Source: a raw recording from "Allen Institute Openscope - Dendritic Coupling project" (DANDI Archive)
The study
Awake, head-fixed mice, free to run on a wheel, watch Gabor sequences or natural movies whose familiar patterns are violated in later sessions. It asks whether coupling between apical dendrites and somata depends on how well visual input matches predictions.

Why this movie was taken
It is one of many recordings, an excerpt not chosen for its content. Female mouse 647715 (Rbp4-Cre;Camk2a-tTA;Ai93, 155 days old) expresses GCaMP6f in layer 5 pyramidal neurons, here in visual area PM; brightening reports calcium rises. Two-photon planes were recorded simultaneously: left, nominal 22 µm, aimed at apical dendrites; right, nominal 316 µm, aimed at cell bodies. Bright cells can ghost at the same spot in the other panel. The clip lasts 50.12 s: 160 frames, each averaging 3 raw frames (9.5 Hz), about 0.31 s apart. The authors motion-corrected and denoised it; contrast is fixed but separate per panel. Scale not recorded. Movies: 'worms' reversed then forward 0.8-9.8 s; 'flower' forward 10.8-19.8 s; 'Touch of Evil' reversed then forward 20.8-29.8 s, forward 30.8-39.8 s; 'worms' forward then reversed 40.8-49.8 s; blank for 1 s between. Running was about 28-36 cm/s, slower (9-24) at 35-42.5 s.

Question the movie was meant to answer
How does calcium activity in each plane vary during forward and reversed movies, and how are the two planes related?

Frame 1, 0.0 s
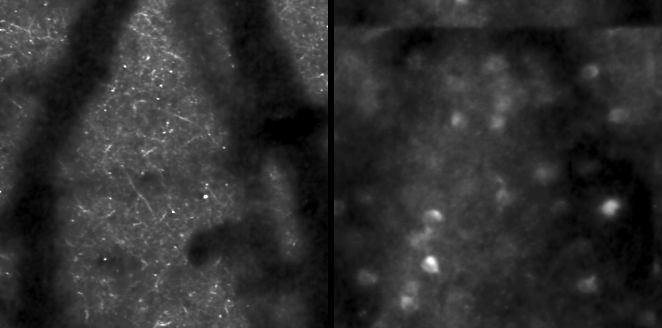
Layer 5 pyramidal neurons of area PM are being sampled at two ends of the same cell type: their apical tufts just beneath the pia, and their cell bodies roughly 300 µm deeper. In the superficial plane GCaMP6f fills thin, branching processes and small bright points, probably dendrites cut lengthwise or crossing the plane, packed between broad pial vessels that carry no indicator. The deep plane holds scattered round somata in a haze of out-of-focus neuropil; vessels overhead probably shade some of its dark areas, so dimness there need not mean silence.

From other work, somata integrate mainly feedforward and local input, while tufts in layer 1 receive much long-range feedback. Backpropagating spikes can carry activity up to the tuft, and dendritic calcium spikes can drive bursts at the soma. Forward and reversed movies will test how these compartments respond, though no tuft here can be traced to its soma.

The mouse is now running before a blank screen, about 0.8 s before reversed 'worms'. A handful of somata are much brighter than the rest, suggesting sparse ongoing activity, perhaps supported by locomotor arousal. One frame cannot separate raised calcium from stronger GCaMP6f expression, so these cells must be seen to change.

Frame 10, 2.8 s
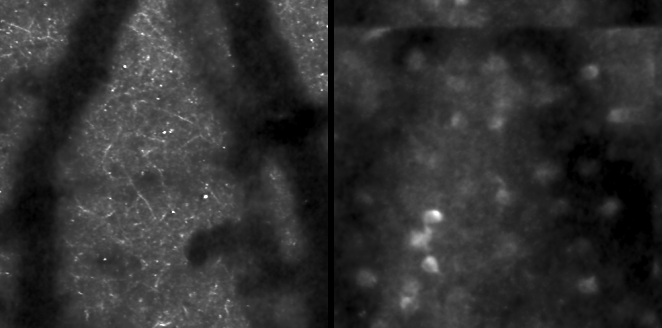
Individual layer 5 neurons are firing at different times rather than as one population. The bright soma beside the dark region on the right dims over about 2 s, so its brightness at the start was largely a calcium transient already ending, not just strong GCaMP6f expression. That is slow for a few isolated spikes, so it probably followed a burst or continued to fire as it faded.

A pair of hazy somata at upper left peaks by 0.6 s and then fades. They rose before 'worms' began at 0.8 s, so the movie cannot have triggered them; ongoing or running-related drive is likelier. An elongated structure at the upper-left edge and a hazy soma near it brighten together at 1.3–1.6 s, late enough to be a response to movie onset.

About 2 s into reversed 'worms', two neighbouring somata in the lower cluster brighten, the second sharply by 2.8 s, while the cell just below has dimmed. Visual drive is possible, but one presentation cannot show it.

In the tufts, scattered puncta fade or strengthen without a plane-wide rise and with no obvious match to the somata. One thin plane cuts each tuft into short pieces, so small spots need not mean local events; in V1, only about 3% of tuft transients were confined to one branch (PMC6974354).

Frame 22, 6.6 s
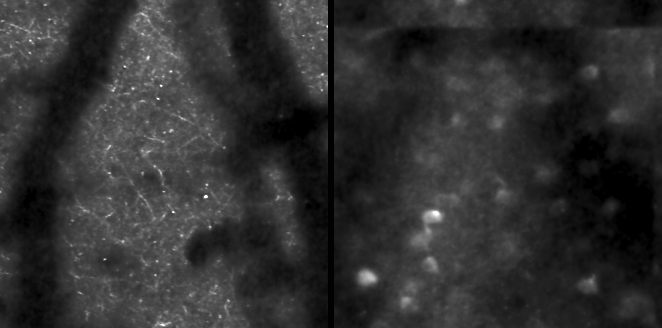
Layer 5 neurons are still firing in separate episodes. In the lower cluster, the top soma peaks near 3.8 s and stays bright throughout, too long for one burst given GCaMP6f's sub-second decay, so it is probably still firing; high resting calcium or indicator could add to it. The two cells below it fade gradually. A soma to their right brightens at 4.1 s and is nearly back to baseline by 5.4 s, as after a short burst. The one at lower left jumps by 6.6 s.

In the tufts, several separated pieces on the right side flare together at 4.1–4.4 s, as that right-hand soma peaks and the top soma starts to ebb. At 6.0–6.3 s a curved dendritic segment and a second piece beside the hooked vessel light up together and have largely faded by 6.6 s, while the surrounding arbor stays steady. Separate pieces sharing one time course are more likely parts of one tuft than a single-branch event, driven by a dendritic spike or a backpropagated burst. The lower-left soma has barely begun to rise then, so nothing shows that it is the parent.

The reversed-to-forward switch has no stated time, so neither event can be tied to it.

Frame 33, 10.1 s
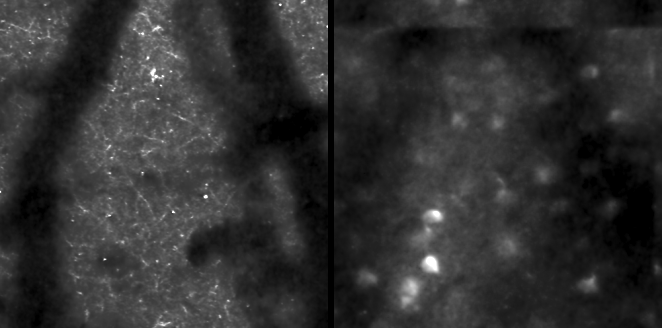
Several layer 5 neurons become active almost together around the end of 'worms', unlike the mostly staggered episodes before. Between 9.5 and 10.1 s the lowest cell in the bright column brightens sharply, with the hazy pair below it; two blurred somata to the right rise more weakly. The blank began at 9.8 s, so this could be a response to the movie's last images or its offset, but shared internal drive or coincidence is equally possible from one trial.

In the tufts, a compact group of puncta and short segments near the apex between the vessels flares in that same window. It is sharp and lies far from the active somata, whereas the ghosts of bright cells here are faint blurred discs, so it is real dendritic calcium. Neighbouring pieces of one tuft may share a dendritic spike or backpropagated burst; synchrony does not show they belong to these somata.

Earlier, the lower-left soma's transient had mostly faded by 7.3 s, as after a brief burst, and the lower-right soma rose briefly at 8.8 s. The top soma brightens further at 7.3 s, then stays high, supporting continued firing.

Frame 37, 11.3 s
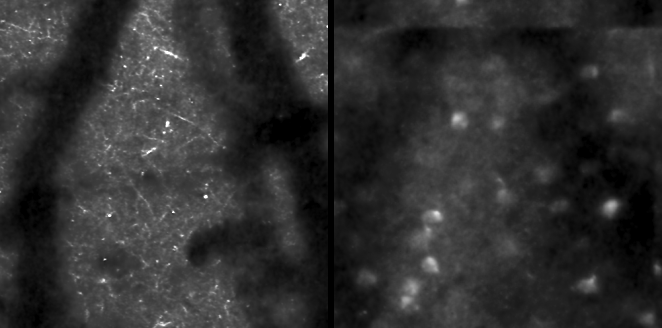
Layer 5 activity passes from the cells active around the end of 'worms' to a different set soon after 'flower' begins at 10.8 s. During the blank, the hazy lower pair and the blurred soma to their right peak at 10.4 s and then fade, while the cell above them decays more slowly, as though its firing tapers off. The top soma dims by 10.7 s and then holds steady, so some of its persistent brightness may be resting calcium or strong expression.

The left cell of the upper-middle pair rises at 11.0 s, and the soma beside the dark region on the right jumps at 11.3 s. That timing fits a response to 'flower' onset, but ongoing firing is possible.

In the tufts, the earlier apical group has faded by 10.7 s. Four separated pieces then rise together from about 11.0 s to a peak at 11.3 s: an oblique segment near the apex, one across the right vessel and two in mid-field. Their climb matches that of the soma beside the dark region, not that of the upper-middle cell, which peaks a frame earlier. They are too sharp and too far away to be its ghost. One wide tuft belonging to that cell would explain this, by backpropagation or a dendritic spike; shared input remains possible.

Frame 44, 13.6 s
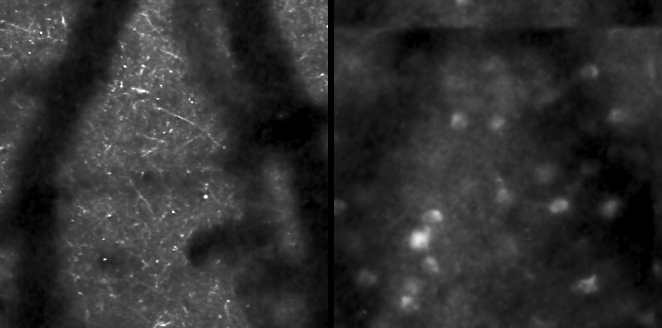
The layer 5 cells active near 'flower' onset fall quiet, and two others take over almost 3 s into the movie. The soma beside the dark region on the right peaks at 11.7 s and is largely back down by 12.6 s, as after a short burst. The left upper-middle soma also fades.

In the lower column, the hazy cell just below and to the left of the top soma climbs gradually from about 12.0 s, then jumps at 13.6 s, probably with a burst. A soma to the left of the right-hand cell begins rising at 13.2 s and jumps in that same frame. No movie transition occurs then, so the movie's content or internal drive could be responsible.

In the tufts, the flaring segments fade by about 12.0 s, leaving a quiet spell until a short segment and nearby puncta near the apex, plus one across the left vessel, light up at 13.6 s. They are sharp and lie far from both active somata, so they are not ghosts. Coincident timing allows shared input or somatic-dendritic coupling, but with two somata rising at once it cannot say which cell, if either, owns these branches.

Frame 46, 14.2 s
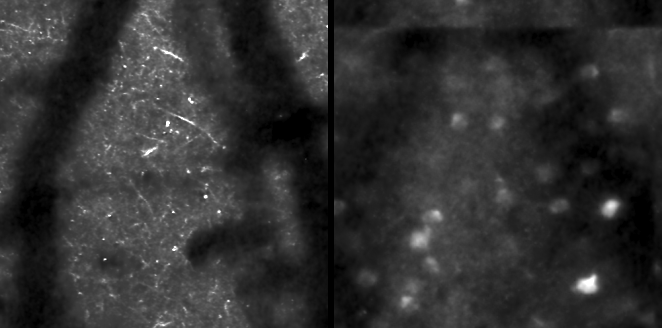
Layer 5 activity shifts again about 3.4 s into 'flower', as two somata at the right fire while the previous pair declines. The soma beside the dark region and the lower-right soma both begin rising at 13.9 s and are strongly bright by 14.2 s; the small first step may only be an onset falling late within an averaged frame. The cell left of the former loses most of its rise within 0.6 s, consistent with a short burst. The hazy cell below the top soma holds through 13.9 s before dimming, so its firing probably lasted longer.

In the tufts, the short apical segment fades by 13.9 s. The same four pieces that flared at 11.3 s, near the apex, across the right vessel and in mid-field, then light up together again, peaking at 14.2 s exactly with the soma beside the dark region, which also fired at 11.3 s. A repeat of the same soma with the same branches makes it likely that they are one neuron, although shared input is not excluded. A long straight dendrite and a few puncta also brighten by 14.2 s; these were silent at 11.3 s, so they probably belong to another cell, perhaps the lower-right one.

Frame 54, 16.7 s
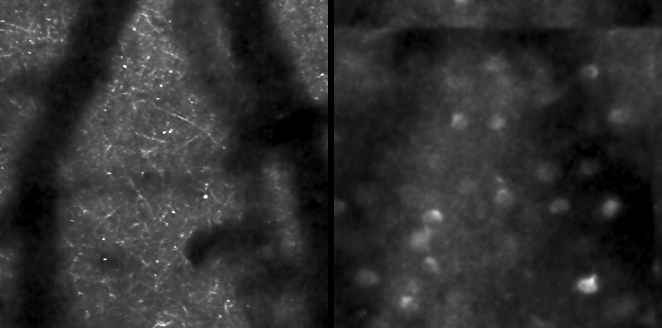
Layer 5 activity thins out midway through 'flower', but one right-hand neuron fires again before the lull. The soma beside the dark region stays high through 14.5 s, dims by 15.1 s and then holds steady, consistent with a burst that stopped. The lower-right soma falls by about a third until 15.4 s, then climbs back almost to its first peak at 16.1 s and decays again. That second bout shows that its lingering brightness is renewed firing rather than resting calcium. The hazy cell below the top soma fades more slowly, until about 16.4 s, suggesting tapering firing.

In the tufts, the long straight dendrite intensifies along its length at 14.5 s while the apical segment is already fading, so the pieces grouped at 14.2 s were not one uniform event. It has largely decayed by 15.1 s, and no sharp tuft flare accompanies the lower-right soma's second bout. In the 15.1 s frame a small patch of low puncta flashes as the lower-left soma briefly brightens; both fade by 15.4 s. One coincidence cannot establish coupling. No movie transition marks these changes.

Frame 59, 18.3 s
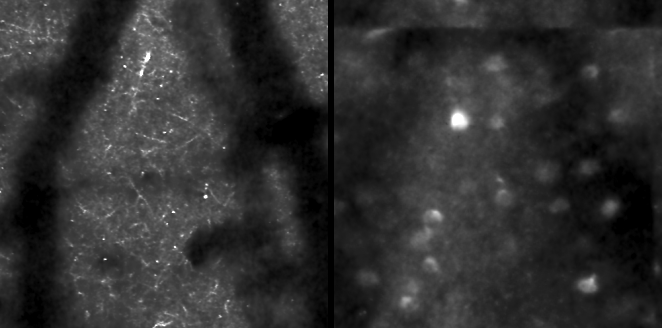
The lull ends about 7.5 s into 'flower', when one layer 5 neuron fires strongly while its neighbours do not. The left soma of the upper-middle pair begins rising at 18.0 s and saturates the display by 18.3 s, probably a high-frequency burst; its right-hand partner stays flat. Earlier, at 17.3 s, a hazy soma above the pair brightens, followed by an elongated structure at the upper-left edge; both then fade slowly, a weaker and separate episode.

In the tufts, a short thick segment near the apex follows the same course, faint at 18.0 s and intense at 18.3 s, with fainter pieces below it. It is sharp and far from the bright soma, so it is not its ghost. The faint first step in both planes may simply mean that the onset fell late in one averaged frame, not that single spikes preceded the burst. Matching onset is what a burst backpropagating into its own tuft, or a dendritic spike driving that burst, would produce. This soma's weaker rise at 11.0 s lit no such segment, which would fit backpropagation reaching the tuft only in strong bursts. Each frame averages about 0.3 s, too coarse to tell which compartment led, and shared input to unrelated cells remains possible.

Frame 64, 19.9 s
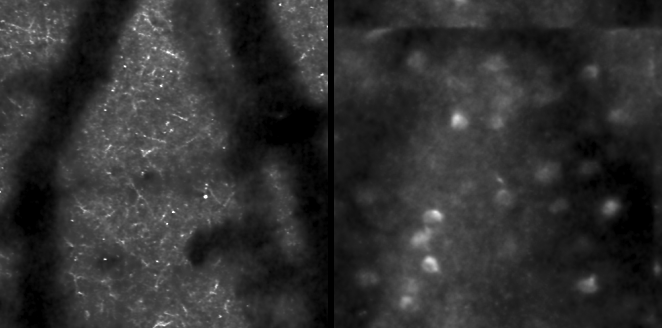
Layer 5 activity passes from one strong burst to a small group of neurons that becomes active as 'flower' ends. The left upper-middle soma stays saturated through 18.6 s and then decays gradually, still elevated at 19.9 s, while the apical segment that rose with it is already fading at 18.6 s. Their matched onset therefore does not extend to matched decay; slower somatic calcium clearance, continued somatic firing or separate parent cells could explain that.

The soma beside the dark region rises briefly around 18.9 s without the four tuft pieces that joined it at 11.3 and 14.2 s, so not all of its activity is seen in those branches. Small segments at lower left and across the left vessel flare then instead. A short, thick dendrite lower down peaks at 19.2 s without a new somatic burst in view; its soma may lie outside the plane.

The lowest bright-column cell drifts up only slightly until 19.5 s and then rises sharply at 19.9 s, as the blank begins at 19.8 s; the hazy cell above it, which had been creeping up, peaks then. The former also rose at the end of 'worms'. The sharp step at the transition fits offset, while late movie content, anticipation or internal drive remain possible.

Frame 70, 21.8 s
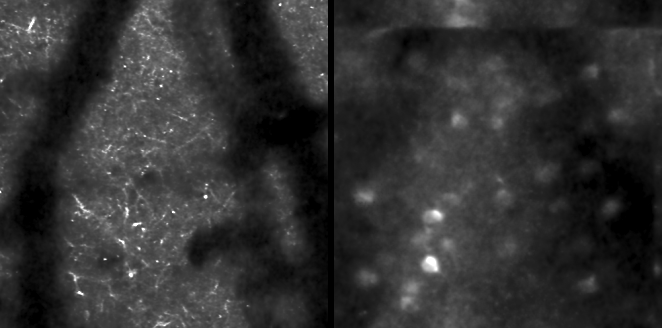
Layer 5 activity again turns over between movies. The hazy lower pair peaks at 20.5 s, 0.7 s into the blank, and then fades; it also peaked about 0.6 s into the blank after 'worms'. That repeat strengthens the case for a response to a movie's end or offset, though two blanks are few. The lowest bright-column cell surges at 20.2 s, eases by 20.8 s, then climbs to its brightest at 21.8 s, probably a second bout of firing.

The soma beside the dark region peaks at 20.2 s, and the same four tuft pieces that flared with it at 11.3 and 14.2 s flare again in that frame. Three coincidences of one soma with one set of branches are hard to put down to chance, so this is probably one neuron seen at both depths.

After reversed 'Touch of Evil' starts at 20.8 s, a far-left soma rises at 21.4 s and strengthens by 21.8 s. Separated segments at lower left light up at 21.4 s with it, with more at 21.8 s, including one across the left vessel. A flare also followed 'flower' onset by 0.5 s, but in different branches and with a different soma. Onset-driven feedback could recruit different cells; backpropagation in each active cell would look the same.

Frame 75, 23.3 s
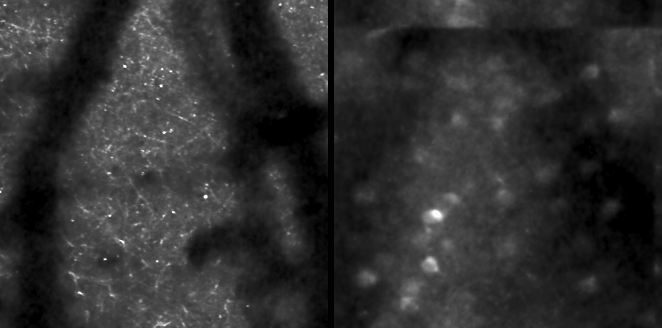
Layer 5 activity moves on within about 1.5 s of reversed 'Touch of Evil' starting. The far-left soma is still raised at 22.1 s and near baseline by 22.4 s, as after a short burst, while the upper branches that rose with it have already faded at 22.1 s. Matching onsets with an earlier tuft decay fit a backpropagated burst cleared faster from thin dendrites, but shared onset input would look similar.

The top soma and the hazy cell above and to its right brighten together at 22.1 s. The first stays high, probably with continued firing, while the second dips, recovers at 22.7 s and then ebbs. The lower-left soma jumps at 22.1 s, holds at 22.4 s and is fading by 22.7 s.

In the lower-left tuft field, two sets of pieces take turns. One, already bright at 21.8 s, peaks at 22.1 s, dips at 22.4 s and peaks again at 23.0 s; another lights up only at 22.4–22.7 s, filling the gap. This alternation suggests interleaved tufts of at least two neurons, firing separately rather than under one shared drive. The first set's double peak resembles that of the hazy cell, but the match is loose and parentage is unknown.

The lowest bright-column cell declines steadily, so its second bout is ending.

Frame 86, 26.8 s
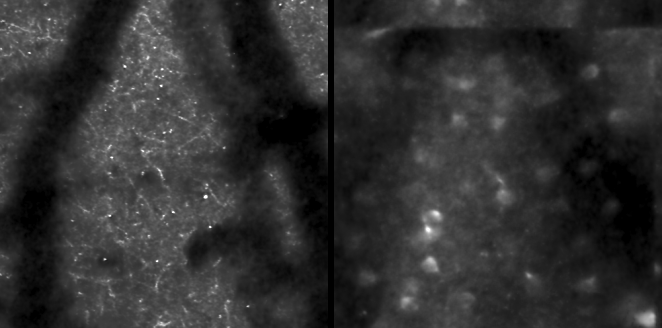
Layer 5 firing passes between neighbours during 'Touch of Evil'. The lowest bright-column cell, which had been declining, rises again by 24.0 s, peaks near 24.3 s and then decays slowly. Because this third bout falls mid-movie, movie endings cannot be this cell's only trigger. The top soma fades until about 24.6 s and steadies. A small cell tucked against its lower edge, distinct from the hazy one that fired at 13.6 s, rises gradually from about 24 s and is clearly brighter by 26.8 s. A hazy soma near the top brightens at 25.2 s, the elongated structure at the upper-left edge at 25.8 s, and a soma at the far lower-right edge by 26.2 s and strongly by 26.8 s.

To the right of the column, a soma and the process apparently leaving it brighten slowly together, probably one neuron with its proximal dendrite.

In the tufts, most lower-left segments fade by about 24.6 s; a curved dendrite and a lower segment stand out at 26.8 s. The curved dendrite nearly overlies the deep process, but it also flared at 6.0 s while that process stayed flat, so it is a real tuft branch rather than a ghost.

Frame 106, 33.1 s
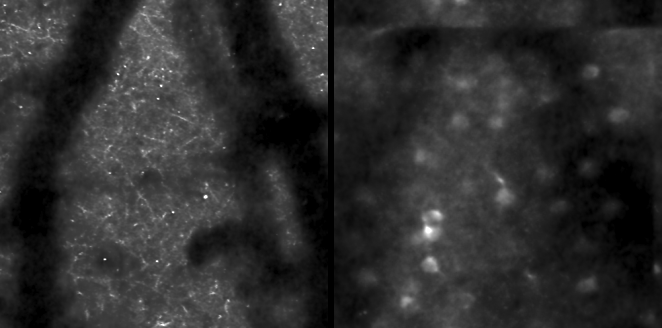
Layer 5 neurons and several tuft branches fire together late in reversed-then-forward 'Touch of Evil', before activity shifts at its end. At 27.1–27.4 s the small cell beneath the top soma saturates the display, and the right-hand soma and its process peak. In the same frames three dendrites around the hooked vessel, two short pieces across the left vessel and one in mid-field flare, fading by 27.7 s. Several neurons probably contribute, through backpropagated bursts, dendritic spikes or shared drive. The small cell falls slowly and begins a second rise by 33.1 s. At 28.4 s another group of pieces at upper left flashes, with no matching soma in view.

The lowest bright-column cell is flat at 29.0 s but intense at 29.9 s, alongside a soma above and left of the column. This cell has now risen around the end of all three movies. That suggests sensitivity to endings, though the blank began only 0.1 s earlier, so late content or anticipation fits as well as offset.

It dips at 30.9 s, then fires again at 31.2–31.5 s, just after forward 'Touch of Evil' starts; it also brightened about 1 s after the previous movie began. No tuft flare follows this onset, so such flares are not obligatory.

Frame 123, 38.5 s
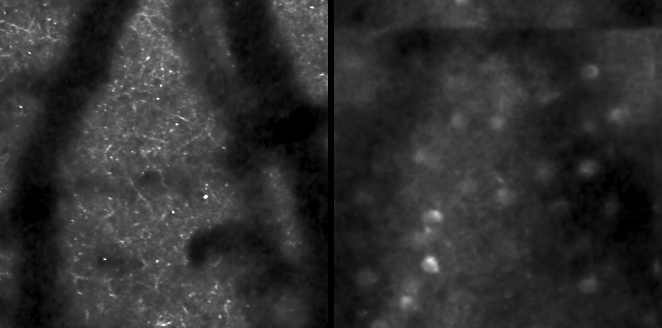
Layer 5 activity changes hands midway through forward 'Touch of Evil'. The small cell beneath the top soma completes its second rise at about 33.7 s, then fades gradually to near baseline by 38.5 s. The right-hand soma and its process also peak at 34.0 s and decline together, strengthening the view that they are one neuron.

In the tufts, two pieces from the 27.1–27.4 s flare return. One across the left vessel peaks with the small cell at 33.7 s, and a mid-field one peaks with the right-hand process at 34.0 s. Each thus repeats its earlier pairing, which favours soma-tuft coupling over chance, though both somata fired close together each time. Puncta beside the left vessel flash as well.

At 35.9 s the lowest bright-column cell saturates the display and another soma bordering the dark region brightens, a cell just above the one that fired during 'flower', which stays silent. Both fade slowly, probably as firing tapers. Low tuft segments flash in that frame and are gone by the next view; parentage remains unknown. For the column cell, this is another bout away from a movie's end. Running slows from 35 s, so a change in behavioural state could contribute as well as movie content.

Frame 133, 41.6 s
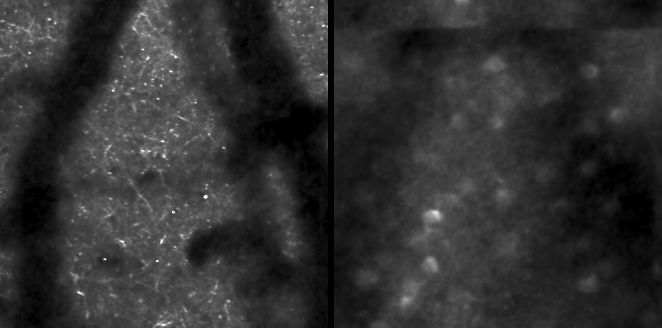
Layer 5 activity winds down as forward 'Touch of Evil' ends, then a new neuron fires just after 'worms' begins. The lowest bright-column cell and the recently active soma bordering the dark region keep fading without a fresh rise at the 39.8 s blank. For the column cell this is the first of four endings to pass without a bout, so endings do not drive it every time. Slower running or its recent burst could have reduced its response.

A diamond-shaped soma near the top, faint at 40.7 s, jumps by 41.0 s, about 0.2 s into 'worms', and is fading by 41.6 s. That fits a brief visually driven burst, though one onset cannot exclude chance.

In the tufts, a segment at the lower edge flares at 40.0 s and central puncta brighten at 40.7 s, before 'worms' starts. By 41.6 s some of the same lower-left pieces that flared twice at 22.1–23.0 s light up again, with apical puncta, while the diamond soma is already fading. The hazy cell above and to the right of the top soma begins rising as they do, as it did then. A common parent is possible, but onset-related input would also fit, since both flares came about a second after a movie began.

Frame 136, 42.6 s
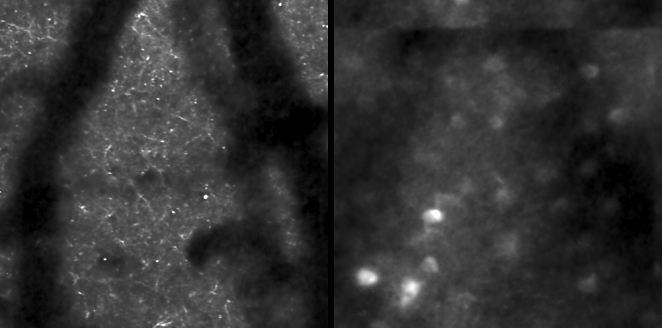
Two lower layer 5 neurons burst about 1.5 s into forward 'worms', after the tuft flare near its onset has ended. The lower-left soma is slightly raised at 42.2 s and intensely bright by 42.6 s, when the upper cell of the hazy pair at the foot of the bright column also jumps. The top soma climbs more gradually from 41.9 s, probably with renewed firing, while the cell between stays flat, so the drive is cell-specific.

The lower-left soma also fired during 'worms' at about 6.6 s. If the direction switched halfway through that clip, both bursts fall at similar points in the forward movie, hinting at a content response. However, running speeds up around 42.5 s, so behavioural state is an alternative, and this cell also fired during 'Touch of Evil'.

In the tufts, the lower-left segments stay bright through 41.9 s and are mostly gone by 42.2 s. Only a short apical segment is bright during the bursts, and it had already begun to rise. These cells' tufts may lie out of plane, or their signals may have faded on the way up: in V1, about 40% of layer 5 somatic transients did not reach the distal tuft (PMC6974354).

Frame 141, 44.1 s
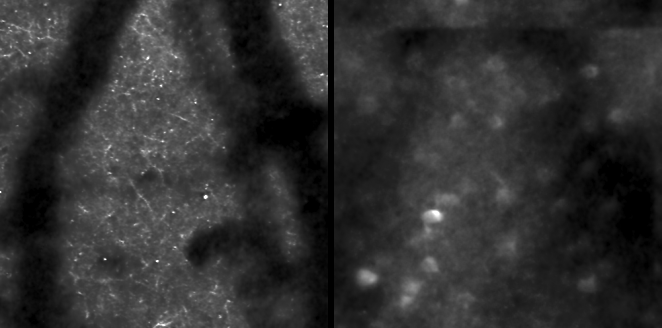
Layer 5 activity narrows again as the two bursts about 1.5 s into forward 'worms' end and one more neuron fires briefly. The soma at the foot of the bright column loses most of its rise by 43.2 s, as after a short burst, whereas the lower-left soma fades gradually and is still raised at 44.1 s, probably because its burst was larger or its firing tapered off. The top soma dims only slightly. A blurred soma to the right of the column rises at 42.9 s, peaks at 43.2 s and is near baseline by 44.1 s.

In the tufts, a short dendritic piece left of centre lights up at 42.9 s with that blurred soma, but is gone by 43.5 s while the soma is still fading. It is sharp and far from that soma, so it is not its ghost; a backpropagated burst cleared faster from a thin branch would fit, as would chance. Separate segments across the left vessel flare at 43.2–43.5 s without a new somatic rise. Their parent cell probably lies out of view, since calcium events confined to the tuft are rare in V1 layer 5 neurons (PMC6974354), but a local event cannot be excluded.

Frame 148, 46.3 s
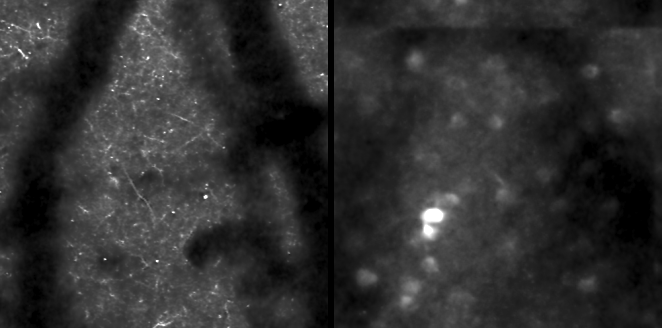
Layer 5 firing builds in the top soma, then spreads to the small cell beneath it as 'worms' passes its midpoint. The top soma rises from 44.8 s, saturates the display and keeps expanding to 46.3 s, so it is probably firing repeatedly rather than in one burst. The cell beneath starts only at 46.0 s and is intense by 46.3 s. A soma near the top rises at 45.7 s, peaks at 46.0 s and begins to ebb. The lower-left soma finishes its decay.

The tufts show no branch that follows the top soma: the long dendrite left of centre stays nearly flat. A hazy patch beside it does track the soma, but patches at the same displacement track other bright somata, so it is crosstalk rather than dendritic calcium. This tuft may lie out of plane. Low segments beside a vessel flash at 44.8 s and one at the lower edge at 45.1–45.4 s, with no matching soma. Segments across the left vessel flare at 46.0–46.3 s as the small cell fires. One of them also lit up with that cell's rises at 27.1 and 33.7 s; a third coincidence makes it likely that the two belong to one neuron.

If the direction reversed at 45.3 s, the later onsets could reflect it, but the top soma rose earlier.

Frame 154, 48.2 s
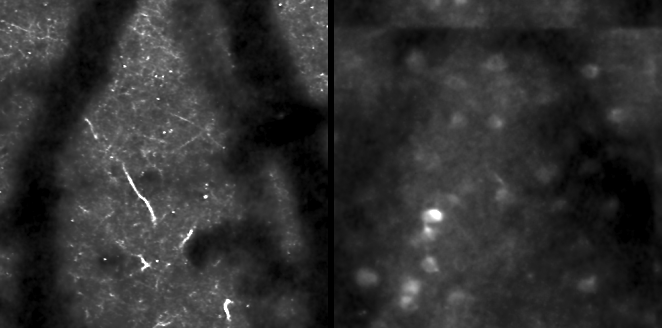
Several apical tuft branches enter a strong calcium event together about 7.4 s into 'worms', with no soma in view firing to match. The piece beside the hooked vessel starts faintly at 47.9 s. By 48.2 s the long dendrite left of centre, a piece above it, a branch point lower down and a curved lower-right segment have all surged, while the surrounding arbor stays steady, arguing against tissue movement. Dendritic spikes or backpropagated bursts in one or more tufts whose somata lie outside the deep plane would fit, as would shared feedback. A hidden soma is likely: in V1, only about 1.4% of layer 5 tuft events lacked a somatic one (PMC6974354). This flare is far from movie onset, so such events are not specific to onsets.

Deeper, the top soma eases while staying very bright, and the small cell beneath fades. The upper cell of the hazy lower pair jumps at 47.6 s with a hazy soma to its right and, weakly, the lower-left soma; then all decline. The lower-left soma and this hazy cell also fired together at 42.6 s, suggesting shared drive. Backpropagation takes milliseconds, so a burst at 47.6 s is too early to explain the main surge at 48.2 s.

